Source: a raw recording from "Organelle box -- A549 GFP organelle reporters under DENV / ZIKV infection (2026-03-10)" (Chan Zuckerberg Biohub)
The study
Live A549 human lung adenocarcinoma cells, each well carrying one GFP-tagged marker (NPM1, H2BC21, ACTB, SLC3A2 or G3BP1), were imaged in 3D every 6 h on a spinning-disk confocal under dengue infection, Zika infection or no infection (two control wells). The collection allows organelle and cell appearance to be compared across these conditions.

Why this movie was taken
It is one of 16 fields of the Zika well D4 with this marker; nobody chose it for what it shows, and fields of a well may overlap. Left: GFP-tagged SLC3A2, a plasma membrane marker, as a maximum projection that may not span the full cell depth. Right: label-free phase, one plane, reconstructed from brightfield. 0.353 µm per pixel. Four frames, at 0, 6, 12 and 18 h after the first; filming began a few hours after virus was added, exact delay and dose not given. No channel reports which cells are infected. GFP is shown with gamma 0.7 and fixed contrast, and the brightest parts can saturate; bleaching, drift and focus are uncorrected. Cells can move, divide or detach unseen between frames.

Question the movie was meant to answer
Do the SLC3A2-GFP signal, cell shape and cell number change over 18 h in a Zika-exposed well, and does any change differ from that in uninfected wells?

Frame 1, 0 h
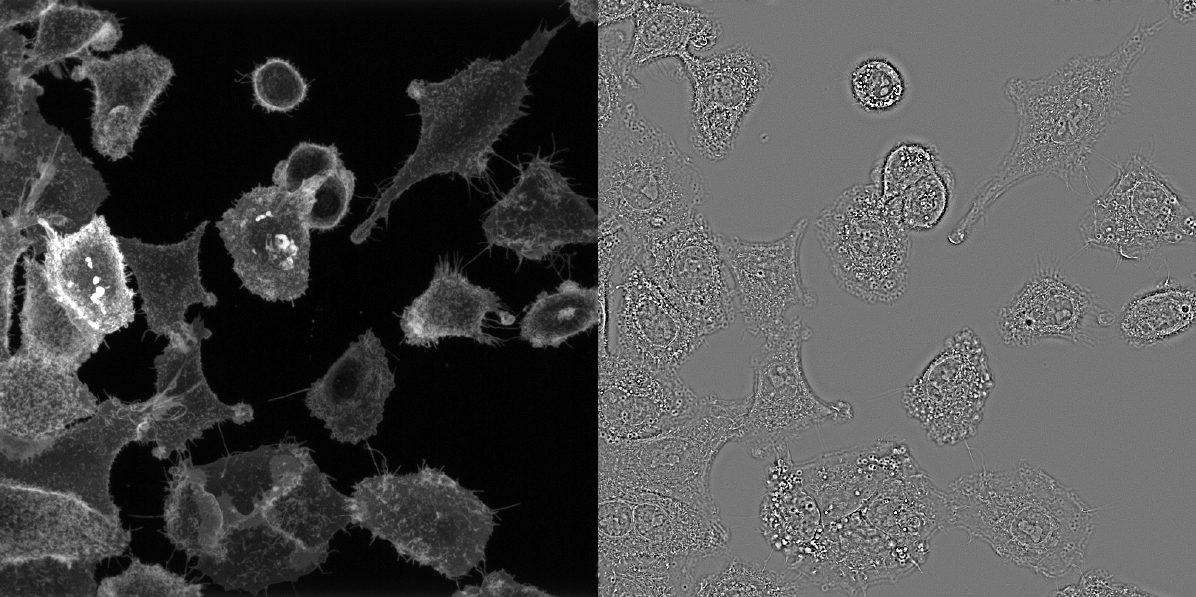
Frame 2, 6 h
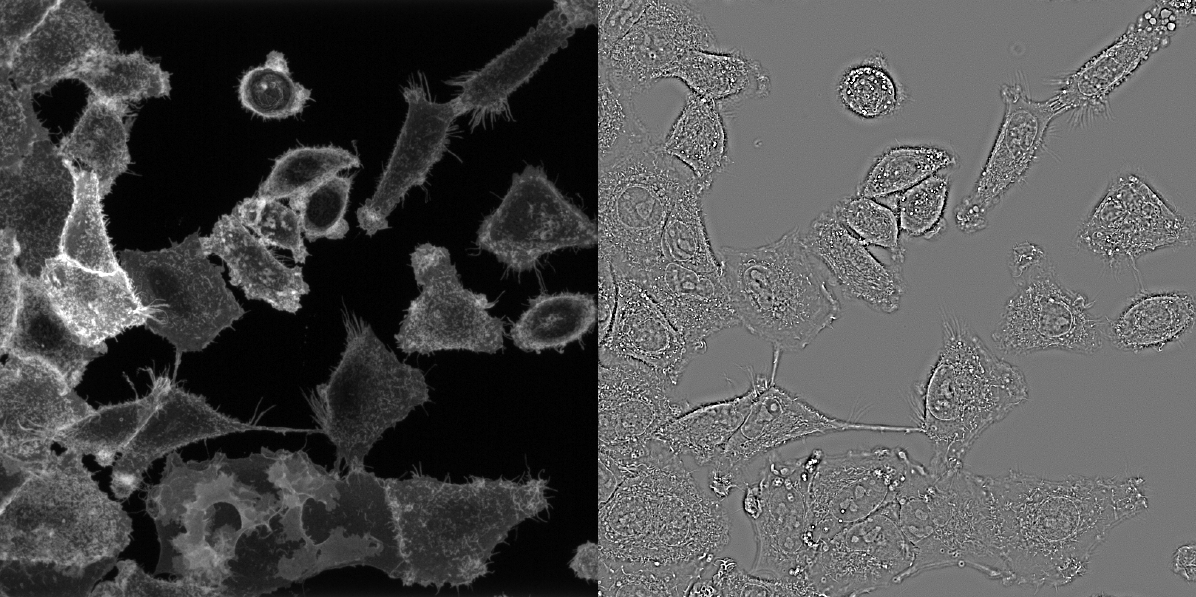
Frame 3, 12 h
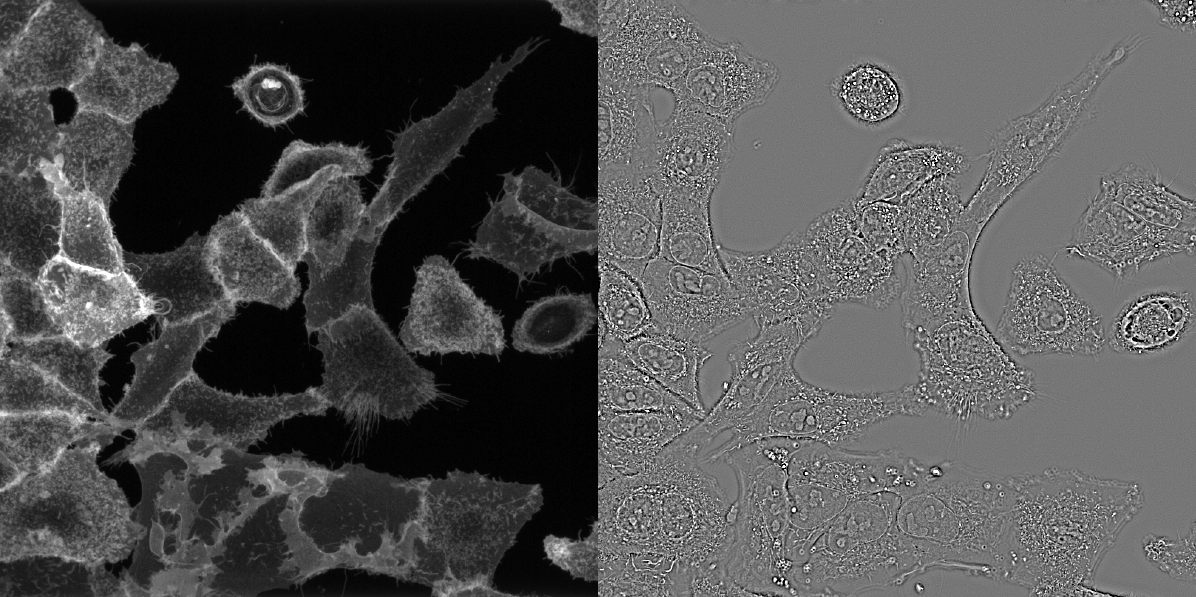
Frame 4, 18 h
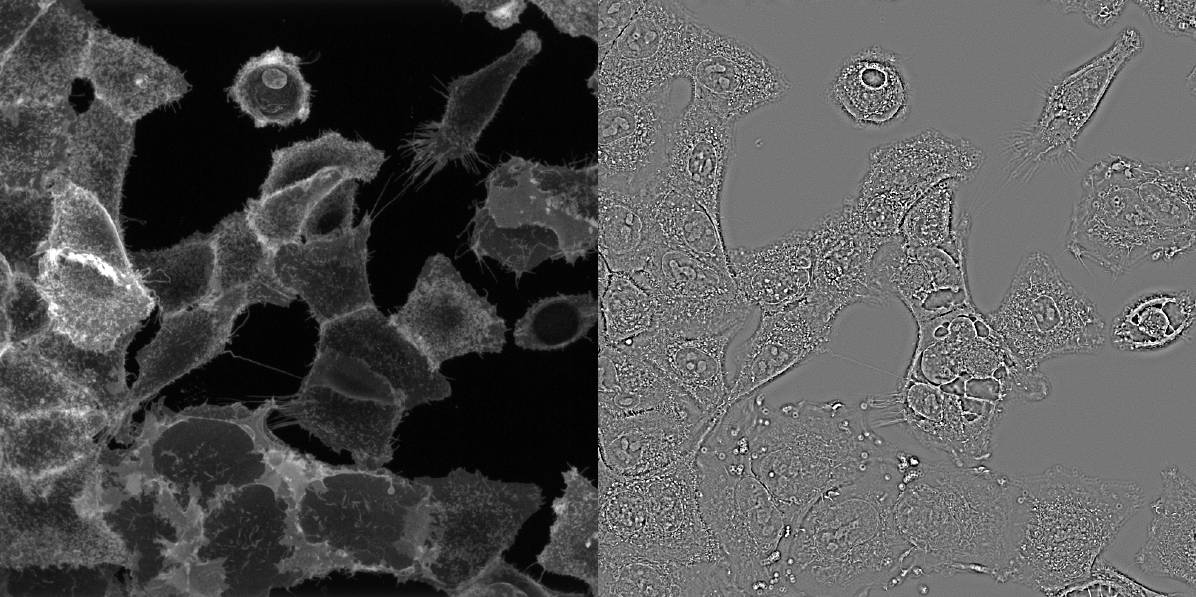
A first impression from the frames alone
Large, mostly SLC3A2-poor vacuoles arise in one isolated cell, then in a local group. Phase frames show clear compartments around the nucleus of the oval cell at 12 h, fewer and larger ones at 18 h, and large compartments packed around nuclei in adjoining chain cells at 18 h. Most have no distinct SLC3A2 rim, which argues against simple plasma-membrane invaginations. Zika is known to swell ER into vacuoles in other human cells (PMC6971992, PMC7508361). The clustering could reflect local spread of infection, inheritance by daughters, or shared local stress. Infection of these cells is an inference, since there is no infection marker.

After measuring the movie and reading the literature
Large clear vacuoles in Zika-exposed lung cells
At least nine cells in three fields of one Zika-exposed well held large clear compartments at the last time point, and none did in two uninfected fields; this looks like the cell vacuolation Zika is already known to cause, but infection of these cells was not tested.

What could not be tested comes first: no channel shows infection, ER or fluid uptake, and no z-stack is available, so cause and membrane identity remain inference.

The compartments themselves are real. In the main movie none of this kind is visible at 0 or 6 h. One isolated oval cell has a ring of them at 12 h, and at 18 h five cells do, of roughly 38 visible nuclei: the oval cell, three adjoining chain cells and one at the bottom edge. Hand-fitted sizes are 6-56 µm². Background and saturation are stable.

At 8 of 8 compartments measured the wall is not enriched in SLC3A2, whereas a different vacuole in a round cell is visibly bright. Most differences lie within the local spread, so this is absence of enrichment rather than proven depletion. It argues against simple surface pockets but not against endosomes that have sorted SLC3A2 away.

The appearance repeats in both other Zika fields, bringing the total to at least nine cells in three fields, though all from one well. Two dengue cells show related forms. On shuffled, rotated tiles at 18 h I scored 7 of 27 Zika, 0 of 18 uninfected and 2 of 9 dengue tiles positive. Three uninfected tiles were doubtful, each with one inclusion, gap or round body. I had seen the fields before, so this was only partly blind, and tiles are not independent. Two automatic detectors did not separate the conditions.

Could the image processing have produced it? The phase panel is one reconstructed plane, which could exaggerate wall contrast, but neighbours in the same frames lack compartments. The GFP maximum projection stacks upper and lower membrane and may omit depth, so it can hide a weak rim. It also cannot show whether chain compartments lie inside cells. Two face each other across a border, and some in the other Zika fields run beside bright membrane. The isolated oval cell is the safest case.

The best account is virus-associated vacuolation, probably ER-derived. The nearest paper opened reports strong, paraptosis-like vacuolation in Zika-infected human myoblasts, and a review describes ER-derived vacuoles by time-lapse. The primary report could not be opened. What is left is a set of live A549 examples with an SLC3A2 read-out.

A tempting extension, that vacuolating cells lose SLC3A2, did not hold: the oval cell fell by about half, but the round cell did not, and lower chain cells were dim beforehand. Local grouping was not tested against chance. Viral antigen with an ER marker would decide the main question.

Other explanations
1. Macropinosomes, endosomes or methuosis-like vacuoles (0.2). For: smooth lumens; the round cell does form an SLC3A2-bright vacuole. Against: no enriched rim at 8 of 8, but SLC3A2 could be sorted away. Needs a fluid tracer.
2. Fluid between or under cells (0.1 overall, higher for chain and border compartments). For: two chain compartments face each other across the cell border with overlapping lamellae, and one in ZIKV_15 and one in ZIKV_10 lie by bright borders. Against: the oval cell is isolated. Needs z-stacks.
3. Well or stress effect unrelated to virus (0.15). For: one well per virus. Against: 0 of 18 uninfected tiles, from two wells that do contain blebbing dying cells.
4. Optical artefact (<0.03).
These overlap, as more than one may apply to different cells. Local grouping (spread, daughters, shared stress) cannot be separated at 6 h sampling and was not tested against chance.

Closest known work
Nearest opened: PMC7508361 (passages). Zika-infected human primary myoblasts, strong vacuolation and ER membrane development at 48 h, called paraptosis-like. Same: large vacuoles in Zika-exposed human cells. Differs: cell type, time, infection verified.
PMC6971992 (review, passages): time-lapse and EM showing extensive ER-derived vacuoles in Zika-infected cells, citing Monel 2017. Same: vacuoles arising live. Differs: ER identity established there.
PMC5470047 (Monel 2017): could not be opened; whether it covers A549 is unchecked.
PMC9431523 (passages): Zika in A549, impedance falls from about 24 h with rounding. Same cell and virus; vacuoles not mentioned in passages returned.
PMC7290589 (passages): Zika in A549; vacuolation appears only in the Monel citation.
PMC9640912 (abstract only): live ER reporter in dengue infection.
Left as new: only live A549 examples with an SLC3A2 read-out, and I cannot exclude that these are in print.

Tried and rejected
Two automatic detectors failed: a closed-rim detector picked up rounded cells and edges and missed clear chain vacuoles; a ridge-length measure gave 190 px in unin2_11 against 218 px in ZIKV_6 at 18 h, and only 147 and 62 in the other Zika fields. Neither separates conditions and neither supports the finding.
General loss of SLC3A2 during vacuolation was rejected: the oval cell fell (mean 0.147, 0.145, 0.096, 0.067) but the round cell with a vacuole did not (0.142, 0.178, 0.198, 0.187), lower chain cells were dim before vacuoles, and one vacuolated ZIKV_15 cell is bright.
The first oval GFP mask segmented background in three of four frames and was replaced by checks. A sixth movie was refused.

